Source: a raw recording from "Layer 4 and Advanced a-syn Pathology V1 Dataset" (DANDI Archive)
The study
Alpha-synuclein preformed fibrils, which seed Lewy-like aggregates, were injected into mouse primary visual cortex (V1), and neuronal calcium was imaged there in vivo months later. This Scnn1a-Cre:GCaMP8s mouse was imaged 4 months after injection; the file does not say whether it received fibrils or was a control.

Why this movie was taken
It is one of many runs collected to follow layer 4 activity over months. It is a visual stimulation run (DG, read as drifting gratings); stimulus times are not stored. Two-photon imaging of GCaMP8s, mainly in layer 4 excitatory neurons, brighter when they fire; aggregates are not labelled. Left: fluorescence, fixed contrast. Right: the same field as dF/F above each pixel's 30th percentile, black 0% to white +42%; fine speckle is noise, embossed edges are tissue motion. Recorded at 10 Hz; four raw frames averaged per movie frame (0.4 s), 150 frames, 0 to 59.6 s, an excerpt (raw frames 21-620 of 1500). Frames were rigidly aligned and smoothed; bleaching is not corrected. No spatial scale; orientation may be rotated or mirrored. Nobody chose this clip for what it shows.

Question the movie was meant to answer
Which cells, if any, change in calcium signal during the run, when, and are changes isolated or shared across the field?

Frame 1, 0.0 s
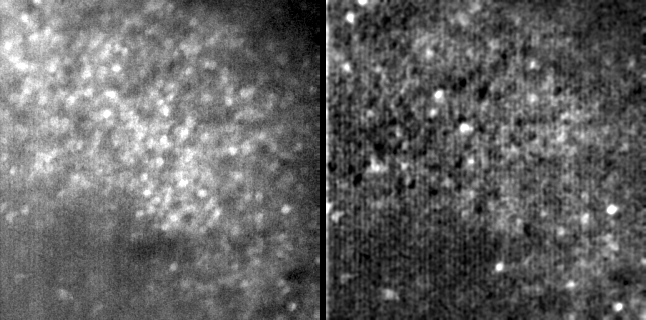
Layer 4 excitatory neurons are the main cortical target of visual thalamus. In mouse V1 many of them prefer particular grating orientations or directions, and they pass this drive to layer 2/3. Spikes open voltage-gated calcium channels, and GCaMP8s reports the calcium that enters, rising quickly and decaying over a few hundred milliseconds, so each 0.4 s frame pools several spikes. The run asks which cells gratings recruit, and whether together or separately. Seeded alpha-synuclein forms inclusions in neurites and somata, and in layer 2/3 of somatosensory cortex fibril seeding raised activity and synchrony [PMC8643497]. Here the treatment is unknown and one run cannot show such an effect.

The labelled somata pack densely through a band across the field and thin out in a dim region below it, probably where a vessel shadows the tissue or the plane leaves the labelled layer. Resting brightness mixes expression, depth and activity, so dF/F is the better guide. Activity is now sparse: roughly a dozen soma-sized spots stand well above baseline, several at the top of the scale, scattered and mostly separated by quiet neighbours. A diffuse elevation of roughly 13% lies over nearly the whole field, least over the dim region; it may be neuropil, meaning summed axons and dendrites, or tissue not yet settled in focus. Without stimulus times, these cells could be grating-driven or spontaneously active.

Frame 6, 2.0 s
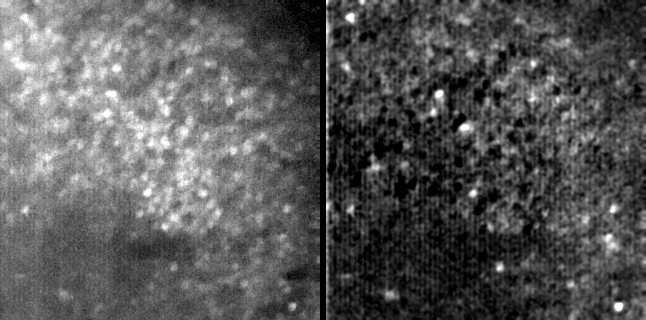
Two things happen on different scales: a few neurons change individually, while the shared background falls. One soma in the lower part of the dense band is quiet until 1.2 s, then stands out at 1.6 and 2.0 s, as a fresh spike burst would make it. A small cluster near the right edge also rises at about 1.6 s, while a bright cell just above it fades over the interval. This looks like cell-by-cell recruitment rather than a population volley.

Several of the brightest cells, including two near the centre, hold their signal throughout. GCaMP8s decays faster than that, so they are probably firing repeatedly, although slow drift in focus or bleaching could also keep them above baseline.

The diffuse signal drops, most clearly on the left and centre, leaving many soma-sized spots at or below baseline. Probably neuropil input and low-level firing have eased, but a small axial shift could dim many cells together.

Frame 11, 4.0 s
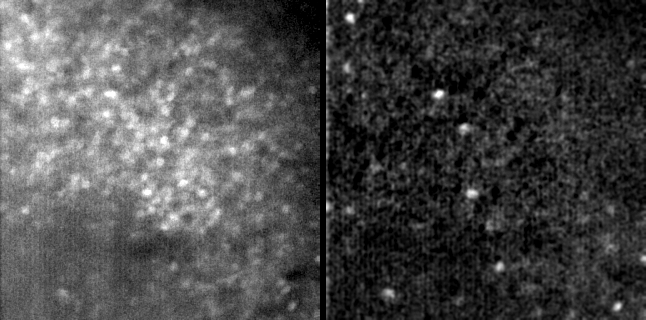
Activity narrows to a small set of neurons, with no population volley. The right-edge cluster that rose at about 1.6 s fades over the next second or so, and a soma in the upper right of the dense band dims from 2.0 s and is lost in the background by about 3.2 s. Such falls fit brief firing that stopped, with calcium then pumped out of the cytosol.

Of the two brightest central cells, the upper stays high throughout. The lower drops at 2.4 s to little more than half its earlier rise and only partly recovers, so its firing has probably eased. The lower-band soma dips at 2.4 s, then recovers and holds to 4.0 s, so it probably fired again, although tissue movement could contribute to the dip.

The diffuse signal also falls and becomes more even, probably from weaker neuropil input, settling tissue or both. Many soma-sized spots that sat below baseline at 2.0 s return towards their surroundings without a matching calcium rise. This makes a small axial shift a more likely cause of that earlier dimming than eased firing.

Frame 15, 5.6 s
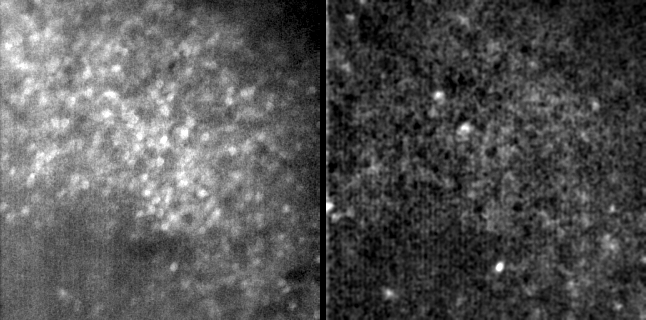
The active set turns over cell by cell, while a broader, weaker rise begins across the tissue. The soma in the lower part of the dense band, high at 4.0 s, dims at 4.4 s and is nearly lost by 4.8 s, so its firing probably stopped. Cells at the upper left and lower right also fade, more gradually. Meanwhile a neuron below the band strengthens from 4.4 s to the top of the scale by 5.2 s, probably through renewed spiking. At the left edge a small group that was already raised at 0 s and had weakened by 3.6 s brightens again from 4.4 s, though edge motion could contribute there.

The two central cells remain raised. Because their neighbour fell within about 0.8 s, slow indicator decay is an unlikely reason for their persistence.

From 4.4 to 5.6 s the diffuse signal climbs in every part of the field, without matching bright somata. Shared neuropil input could produce this. The somata brighten slightly more than the spaces between them, so a small focus shift remains possible.

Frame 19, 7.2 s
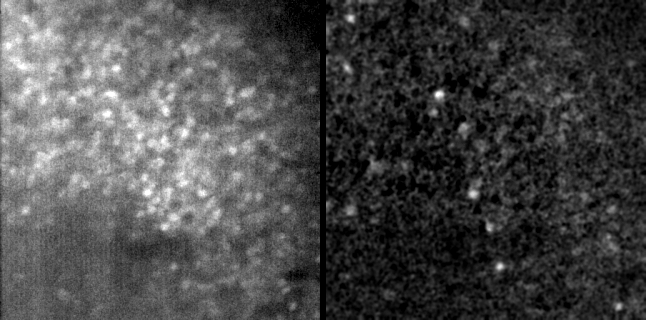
Layer 4 activity keeps turning over cell by cell as the broad rise reverses. In the lower part of the dense band, the soma that had dimmed at 4.8 s builds again from 6.0 s to a peak near 6.8 s, and a second just below it stands out clearly only from 6.8 s. A neuron in the lower right corner also strengthens by 6.4 s. These staggered onsets fit separate spike trains better than one synchronous volley, although cells sharing a stimulus could still respond with different delays.

The two long-active central neurons now diverge: the upper stays high while the lower fades gradually, probably because its firing slows. A third, weaker soma close beneath the upper one flickers in and out. The neuron below the band also weakens but remains active.

The diffuse signal, still raised at 6.0 s, falls to a low level by 7.2 s across the field, most in the lower right. Neuropil input may have eased, but soma-sized spots again drop below baseline, as at 2.0 s, so axial motion probably contributes.

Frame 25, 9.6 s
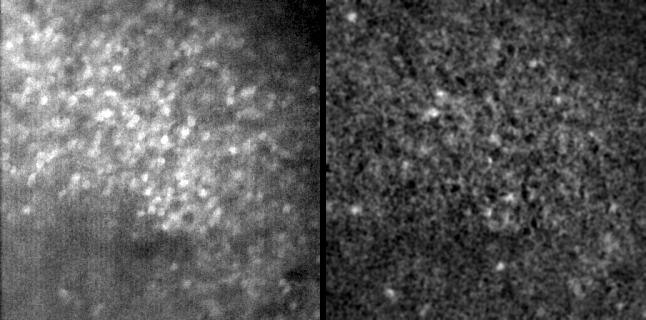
The two long-active central neurons both lose calcium, but at different rates, while activity elsewhere in the dense band fades. The lower one keeps declining after 7.2 s and is near background by 8.8 s. The upper one holds until about 8.0 s and then weakens. The smaller soma just beneath it, seen on and off since the start, is raised from 7.6 s and matches or exceeds the upper cell by 9.2 to 9.6 s. Separate time courses in neighbouring somata suggest separate firing, although the tissue also slips sideways slightly at 8.8 s, which makes the exact ranking of the close pair insecure.

In the lower dense band, the soma that peaked near 6.8 s declines from 7.6 s and is lost by 8.8 s, so its firing has probably ended. The neuron below the band weakens but persists.

The diffuse signal reaches a low at 8.4 s, then climbs across nearly the whole field by 9.6 s. This second broad rise could reflect shared neuropil input, perhaps grating-evoked. However, paired dark and bright edges around the lower-band somata show tissue movement, so the small bright spots there are not secure responses.

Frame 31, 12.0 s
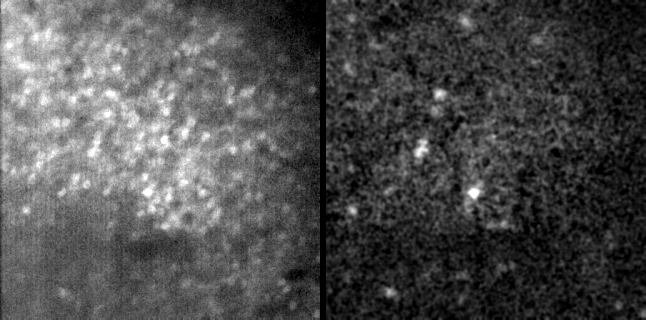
A layer 4 neuron that has fired before responds far more strongly while the broad signal wavers around it. The soma in the lower dense band that was active near 2 to 4 s and again near 7 s, at the band's left margin, reappears by 10.4 s, reaches the top of the scale by 10.8 s and stays bright to 12.0 s. Raw fluorescence brightens too, and most neighbours do not follow. Over a second at this level suggests sustained spiking rather than one brief burst, as the return of a preferred grating or a spontaneous bout could produce.

Of the close central pair, the smaller lower cell drops for a single frame at 10.4 s and is back by 10.8 s, so motion is the likelier cause of that dip. The upper strengthens again to 11.6 s, then eases. Two touching spots left of centre, probably adjacent somata, stand out only at 12.0 s, so shared input is possible, but their persistence is untested. The neuron below the band fades out.

The diffuse signal rises at 10.0 s, dips at 10.4 s, recovers, then falls by 12.0 s. Embossed texture at 10.4 to 10.8 s implicates motion, weakening the earlier suggestion of a grating-evoked neuropil rise.

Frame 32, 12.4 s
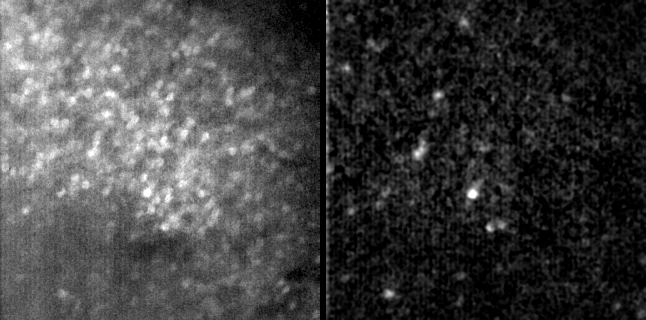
A few neurons hold their calcium signal while the shared background drops sharply, so the activity here still belongs to individual cells. The strongly responding soma at the left margin of the lower dense band stays at the top of the scale, which extends its probable sustained spiking. A faint extension beside it could be a proximal dendrite, a neighbour or motion smear.

The two touching spots left of centre persist for a second frame, so they are less likely to be noise. The upper one dims more than the lower, which suggests two cells with different firing, though they are too close to separate securely. At the bottom edge of the band, one soma brightens in both dF/F and raw fluorescence, probably from new spiking. One soma in the dim region also remains raised.

The diffuse fall spans the whole field within 0.4 s, while the bright somata shift slightly together. Tissue movement therefore probably contributes, alongside any drop in neuropil input.

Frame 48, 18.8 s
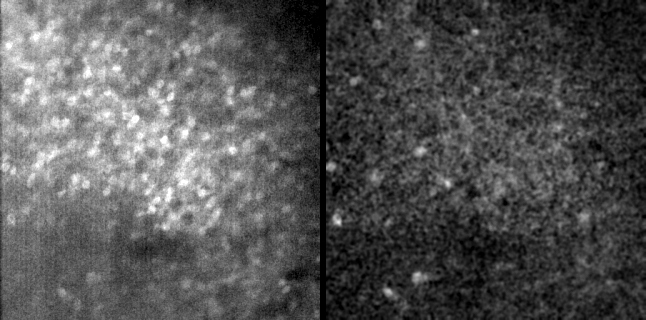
Layer 4 passes through a quiet trough, then a shared calcium rise returns with a partly different set of active neurons. The strongly responding soma at the left margin of the lower dense band weakens by 13.6 s, is faint at 14.4 s and is gone by 15.6 s. That is slower than GCaMP8s decay alone, so its firing probably tapered off. The touching pair left of centre also fades, and by 16.8 s almost the whole field is at or below baseline. One soma in the dim region stays raised throughout, which suggests continued spiking, though a slow local focus shift could contribute.

Activity returns to the touching pair's site from 17.6 s, so one or both of those cells probably fire again. A second pair of adjacent somata, lower in the band, brightens at 17.6 to 18.4 s, before the broad rise peaks. By 18.8 s others stand out, including one at the left edge and a neighbour of the persistent dim-region cell.

The diffuse signal climbs from 17.2 s and jumps at 18.8 s, by about 5% on average since 17.6 s and up to 12% over the densely labelled tissue. No sideways shift accompanies it, so shared neuropil drive is plausible, but axial motion is not excluded.

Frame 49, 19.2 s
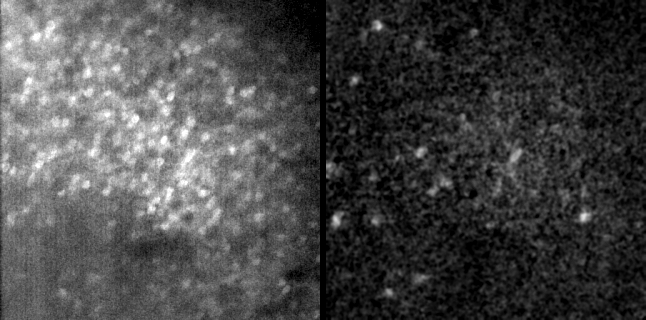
Individual layer 4 neurons gain calcium while the shared background falls. A soma right of the dense band, faint at 18.8 s, is now strongly raised, and one near the upper left edge also strengthens. New spiking is probable in both because they rise against the general fall. The site left of centre where the touching pair lies holds its signal, consistent with continued firing, while another soma nearer the top fades. In the dim region, one of two neighbouring cells drops sharply and the other weakens less.

Lower in the band, both members of the second pair are still raised, but too weakly to rank. An elongated spot also appears in the centre of the band, about twice as long as wide. Other active somata in the same frame stay nearly round and show no common tilt, so motion smear is an unlikely cause; a soma with a proximal process, or two merged cells, is more probable.

The diffuse signal falls by about 4% within 0.4 s, most where labelling is dense, and without a sideways shift. Easing neuropil input fits this, but a small axial movement cannot be excluded.

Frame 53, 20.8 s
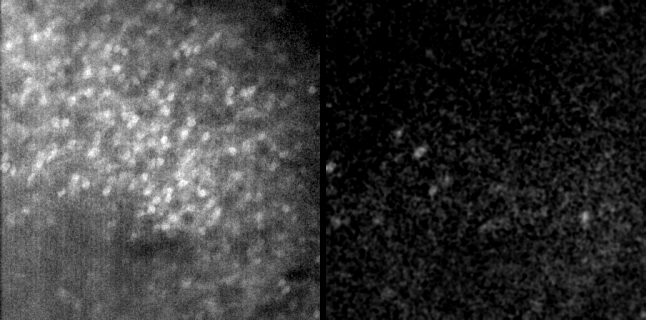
Layer 4 enters another quiet trough, with most of the recently active neurons losing their calcium signal within about 0.8 s. The upper-left cells, the left-edge soma and both neighbours in the dim region fade to near background by 20.0 to 20.4 s, ending the long elevation of the persistent dim-region cell. Reduced spiking would allow this, but so many cells dimming with the background also fits a focus shift.

The soma right of the dense band is an exception: it stays clearly raised to 20.4 s and weakens only by 20.8 s, so its firing probably outlasted the others'. The touching pair's site left of centre dips, then recovers at 20.8 s, as a spot just above it and the second pair lower in the band weakly reappear. Shared input could drive that local return, although one frame cannot exclude motion.

The diffuse signal falls unevenly, going darkest over the upper left while the lower right partly recovers. A slight tissue tilt could produce this gradient, as could regional differences in neuropil input.

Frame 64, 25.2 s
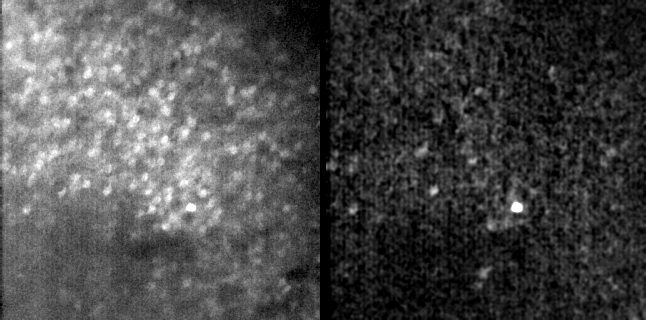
A small group of layer 4 neurons fires together, and then one of them produces an exceptionally strong response. At 21.6 to 22.0 s about nine scattered somata rise at once, including one in the upper centre of the band, one nearby, one at the left edge and one in the lower dense band. The tissue does not shift sideways, and most cells stay quiet, so shared input to a subset is plausible, with a small axial shift as the alternative. Most fade by 23.2 s. The upper-centre soma reappears at 23.6 s after a dip, so probably fires intermittently. A dim-region cell rises alone at 22.4 to 23.2 s, and the soma right of the band sinks into the background by about 22 s.

The lower-band soma of that group is modestly raised again from 23.6 s. It jumps past the top of the scale at 24.8 s and saturates raw fluorescence too, while most neighbours do not match it. Closely spaced spikes probably let calcium entry outpace clearance. The faint glow beside it could be dendrites, neighbouring neurons or out-of-focus light.

The diffuse signal rises at 21.6 s, reaches a trough by 24.4 s and rebounds from 24.8 s. Striped, embossed texture at 25.2 s makes motion likely there, leaving the smaller spots that return with it uncertain.

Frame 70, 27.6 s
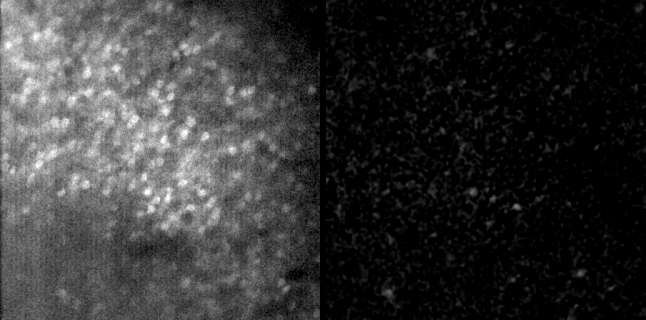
The strongest-responding neuron winds down over about two seconds. It stays at the top of the scale to 26.4 s, but in raw fluorescence it is already shrinking towards its neighbours' brightness. By 27.2 s it is clearly weaker, and by 27.6 s only a trace remains. Tapering spikes followed by calcium clearance probably explain this, because GCaMP8s decay alone should be faster, although clearance after so large a load can be slow.

At 25.6 s about ten scattered somata are raised with it, including one just above it and one in the band's centre. Most of them also rose together at 21.6 s, so shared input to a recurring group is possible, although tissue motion began at 25.2 s. Most fade by 26.4 s; a cell in the upper band lasts slightly longer.

The diffuse signal rises to 26.8 s, then collapses across the field by 27.6 s, to about the same low level as the troughs near 16.8 and 24.4 s. The spaces between somata lose slightly more than the somata do, and somata remain crisp, so easing neuropil input may contribute, but a focus shift remains possible. Two spots in the lower dim tissue emerge from about 27.2 s and hold against the fall, either from new firing or from cells moving into focus.

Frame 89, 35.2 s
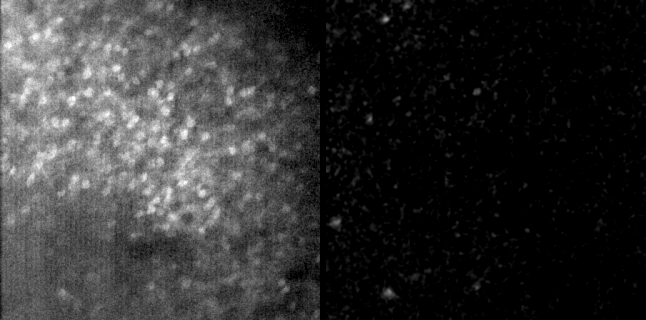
Layer 4 stays mostly quiet, broken by short-lived local activity rather than a population volley. By 31.2 s two neighbouring somata near the upper left edge, and a third slightly apart, rise with the diffuse signal around them, and the area brightens in raw fluorescence, while tissue on the right stays below baseline. Shared local input could drive this patch, but tissue tilt could produce the same gradient. One soma in the lower band also stands out from 30.8 s. These cells are lost by 32.8 s, so their probable spiking was brief.

The upper-centre soma that fired at 21.6 s returns weakly from 31.6 s and strengthens by 34.0 s, as another farther left rises with a field-wide increase. Both remain above background at 35.2 s after that increase collapses, favouring real firing. One of the upper-left pair and a dim-region cell have also returned, probably firing intermittently.

The low background since 27.6 s may partly reflect bleaching, although its swings are too fast for bleaching alone.

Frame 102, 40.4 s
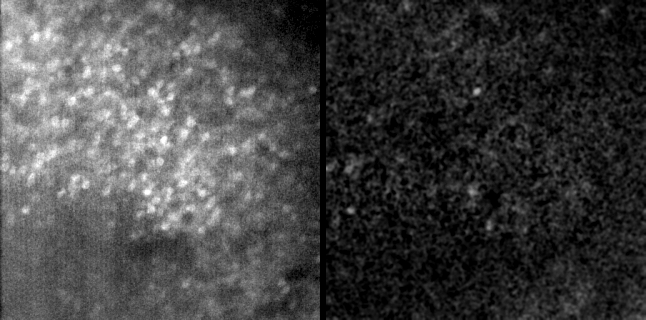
Layer 4 activity narrows to a few independently active neurons. A soma at the lower left edge of the dense band fires hardest: absent at 36.0 s, it reaches the top of the scale by 36.8 s and also stands out in raw fluorescence. It then weakens, is lost by 38.8 s and returns modestly at 40.4 s, as two separate spike bursts would look.

The upper-centre soma behaves differently, dipping at 36.8 s and then staying strong from 37.6 s to a peak near 39.6 s. Because it peaks while the diffuse signal falls, renewed spiking is more likely than a focus shift. The soma farther left peaks at 37.6 s and fades, and the dim-region cell is gone by 36.0 s.

The diffuse signal rises at 36.8, 38.8 and 40.4 s, with dips between. This partial recovery cannot come from bleaching; neuropil input or axial motion could drive it. Two spots in the lower central band appear only with the last rise, so they remain uncertain.

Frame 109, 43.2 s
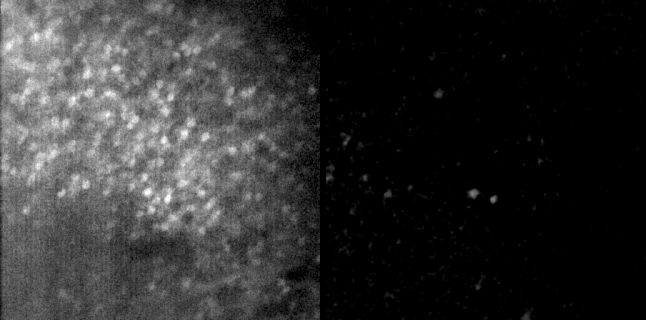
A small group of layer 4 neurons in the lower central band gains calcium as the upper-centre cell falls silent. That upper-centre soma fades by 40.8 s and is lost by 41.2 s, so its long firing bout has probably ended. Of the two uncertain lower spots, the upper is now a credible active neuron: it is the lower-band soma that fired strongly at 10.8 to 12.8 s, and after a dip at 41.2 s it strengthens to 42.4 s and survives the background fall. The lower weakens and is lost. A soma just beside the survivor joins at 42.8 s and brightens in raw fluorescence, and its later onset suggests separate recruitment.

The lower-left soma peaks again near 41.6 to 42.4 s, then disappears. The upper of the two central neurons that were active through the first 13 s, left of the silenced upper-centre cell, returns by 42.4 s. It looks dimmer at 43.2 s only because its surroundings fall; against them it holds, so it is probably still firing.

The diffuse signal drops below baseline almost everywhere by 43.2 s. The real loss averages 6%, ranges from about 3 to 10% between regions and grows with tissue brightness. That argues against a change in stray light; easing neuropil input, axial motion or weaker excitation remain possible.

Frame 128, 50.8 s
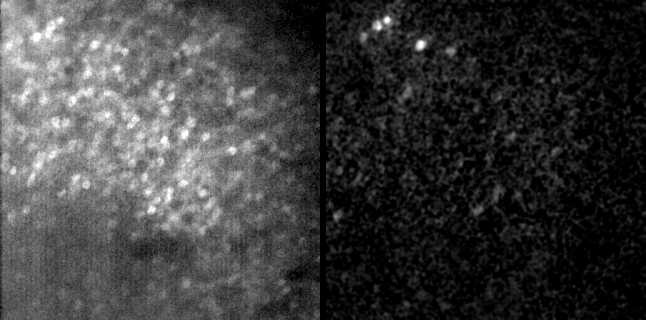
Layer 4 activity passes from the lower central band to a cluster of neurons near the upper left edge. There, one soma rises from 48.8 s and is at the top of the scale by 49.2 s, while the background is very low. Three or four others join only at 50.8 s: a touching neighbour, a strong cell slightly apart and weaker spots. Raw fluorescence brightens there too, so new spiking is probable. Three of these cells also rose together at 31.2 s, so shared input or local recurrent excitation is plausible, but the background has also risen, so motion may lift the weaker spots.

In the lower central pair, the dimmer soma is lost by 44.4 s. The brighter one weakens by 45.6 s, strengthens to 48.4 s, then fades, which suggests a second firing bout. An elongated soma at the lower left flares from 46.4 s, peaks at 46.8 s and is nearly gone by 48.0 s. It returns more weakly at 48.8 to 50.4 s, so it probably fired in two bouts. Its shape and tilt are the same each time, which favours a process or two merged cells over motion smear.

The diffuse signal recovers by 46.0 to 47.2 s, collapses, then returns by 50.8 s, without a field-wide volley.

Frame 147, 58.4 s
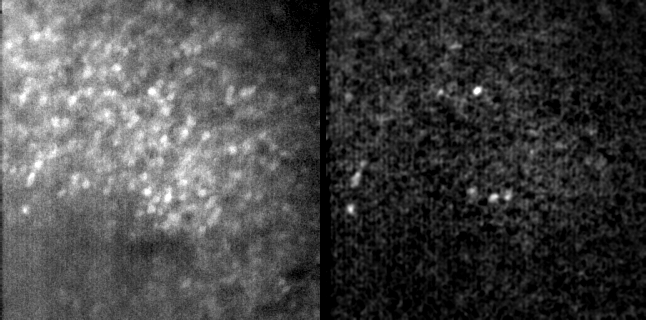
Layer 4 activity leaves the upper-left cluster and passes through several separate neurons lower down before the upper centre fires. Most of the cluster weakens by 52.4 s, the cell slightly apart lasts to about 53.2 s, and only traces remain by 54.4 s, so its firing probably wound down. Meanwhile the lower-left soma bursts to the top of the scale at 52.4 s, with two lower-band somata raised beside the same moment, from 51.6 to 52.8 s. A dim-region soma then fires alone at 54.0 to 55.6 s, peaking near 54.8 s, and one cell of the upper-left cluster flares again at 55.2 s.

The upper-centre soma, active earlier at 21.6 s and 34 to 40 s, rises from 55.6 s, reaches the top of the scale with clear raw brightening by 57.2 s and stays high at 58.4 s, so sustained spiking is likely. A lower-band soma gives an even larger rise, about 50% over its surroundings at 57.6 s, and is already fading at 58.4 s. The elongated lower-left soma peaks at 56.0 s, dips and partly returns; the cell below it brightens strongly by 58.0 s.

Three lower-band somata stand out at 58.4 s. The rightmost is the one that peaked at 57.6 s, and its immediate neighbour appears only as it declines, so their firing is staggered, though blurred, striped tissue suggests motion. The diffuse signal peaks at 51.2 s, falls after 52.0 s and recovers from 57.2 s without a field-wide volley.

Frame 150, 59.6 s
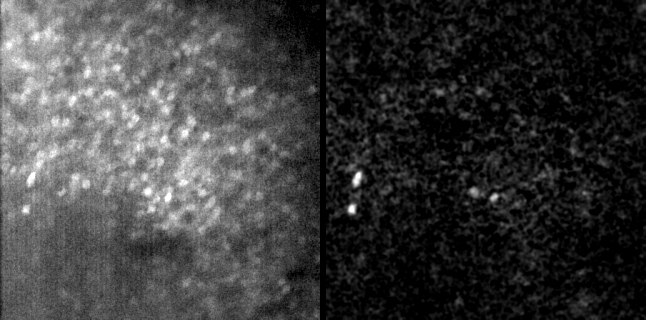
Layer 4 activity ends the excerpt with a few neurons active and no field-wide volley. The elongated lower-left soma jumps to the top of the scale at 58.8 s and stays strong to 59.6 s, also standing out in raw fluorescence, so it is probably firing again in a sustained bout. The cell below it keeps falling from its 58.0 s peak as its neighbour jumps, then rebounds by 59.6 s. A shared focus shift would not easily produce these opposite changes. The elongated shape persists while other active somata stay compact, favouring a process or two merged cells over motion smear.

The upper-centre soma loses calcium stepwise to a trace, so its firing has probably stopped; a neighbour to its left rises at 58.8 s and fades by 59.6 s. Of the three lower-band somata, the rightmost is lost by 59.2 s, but the other two outlast the falling background, making them more credible responses than the blur at 58.4 s allowed. These two also fired together at 42.8 to 44.0 s, so they may share input. Whether gratings drove any of this remains unknown.

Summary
Layer 4 excitatory neurons receive visual thalamic input and relay it towards layer 2/3. GCaMP8s reports calcium entering as they spike, so sustained brightness probably means repeated firing. Over the minute, a small, changing set of neurons was active. No field-wide volley of somata occurred, but small scattered groups rose together a few times.

At 0.0 s about a dozen somata stood above baseline. Of two bright central neurons, the lower faded by 8.8 s and the upper by about 14 s. A soma in the lower band fired at 1.6 to 4.4 s and near 6.8 s, then more strongly at 10.8 to 12.8 s. About nine somata rose together at 21.6 s and ten at 25.2 s, when one lower-band cell, over the top of the scale from 24.8 s, saturated the display before winding down by 27.6 s. Brief local activity followed near 31 s; single-cell bouts came at 36.8 to 42.4 s and an upper-left cluster at 48.8 to 52 s. A lower-left soma burst at 52.4 s, an upper-centre soma was active from 55.6 to 59.2 s, a lower-band soma peaked at 57.6 s, and lower-left and lower-central cells remained active at 59.6 s.

The diffuse signal rose and fell repeatedly, probably mixing neuropil input with motion. Most of its net loss, about 7%, came in the first 12 s as somata became crisper, which suggests settling focus; bleaching may explain part of it and the slower decline afterwards.

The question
The movie answers this partly. It shows clearly that some cells change, and roughly when: for example one lower-band soma at 10.8 s, another at 24.8 s, the upper-centre soma at 56.0 to 57.6 s and the lower-left cells at 58.0 to 59.6 s. Most changes are isolated, but groups also rise together, scattered at 21.6 and 25.2 s and clustered in the upper left at 50.8 s. From 14 s on, co-activity among 27 tracked active cells was slightly above chance. Field-wide changes in the diffuse signal also occur, including the rise by 9.6 s and the falls at 12.4 and 27.6 s, but motion prevents a secure neural reading. Grating responses, orientation tuning and any effect of alpha-synuclein cannot be judged without stimulus times, treatment and a comparison animal.

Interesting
1. The same sites reactivate. A lower-left soma is raised through much of the first 10 s and at 36.8, 42.0, 52.4 and 58.0 s; a lower-band soma at 1.6, 6.8, 10.8, 42 to 49 and 58.4 s; the upper-centre soma at 21.6, 34 to 40 and 57 s. Repeated preferred stimuli or intrinsically high firing could explain this. Fairly sure of the sites, unsure of the cause; align traces to the stimulus log and compare with grey-screen runs.

2. Neighbours can differ in timing. Of the central neurons, one faded about 5 s before the other; in the lower band one soma declined at 58.4 s as its neighbour began; and the lower-left pair moved oppositely at 58.8 s. Different tuning or local inhibition could cause this. Moderately sure that they differ, unsure why; test with motion-corrected, neuropil-subtracted traces, tuning measurements and interneuron silencing.

3. Small groups recur. Seven of the nine sites that rose at 21.6 s rose again at 25.2 s, and three upper-left cells active together at 31.2 s were recruited again by 50.8 s. Shared thalamic input or recurrent excitation could bind such groups. Low to moderate confidence, because a repeated axial shift could lift the same cells; test across all 1500 frames, with a red structural marker to exclude axial motion, then by single-cell photostimulation.

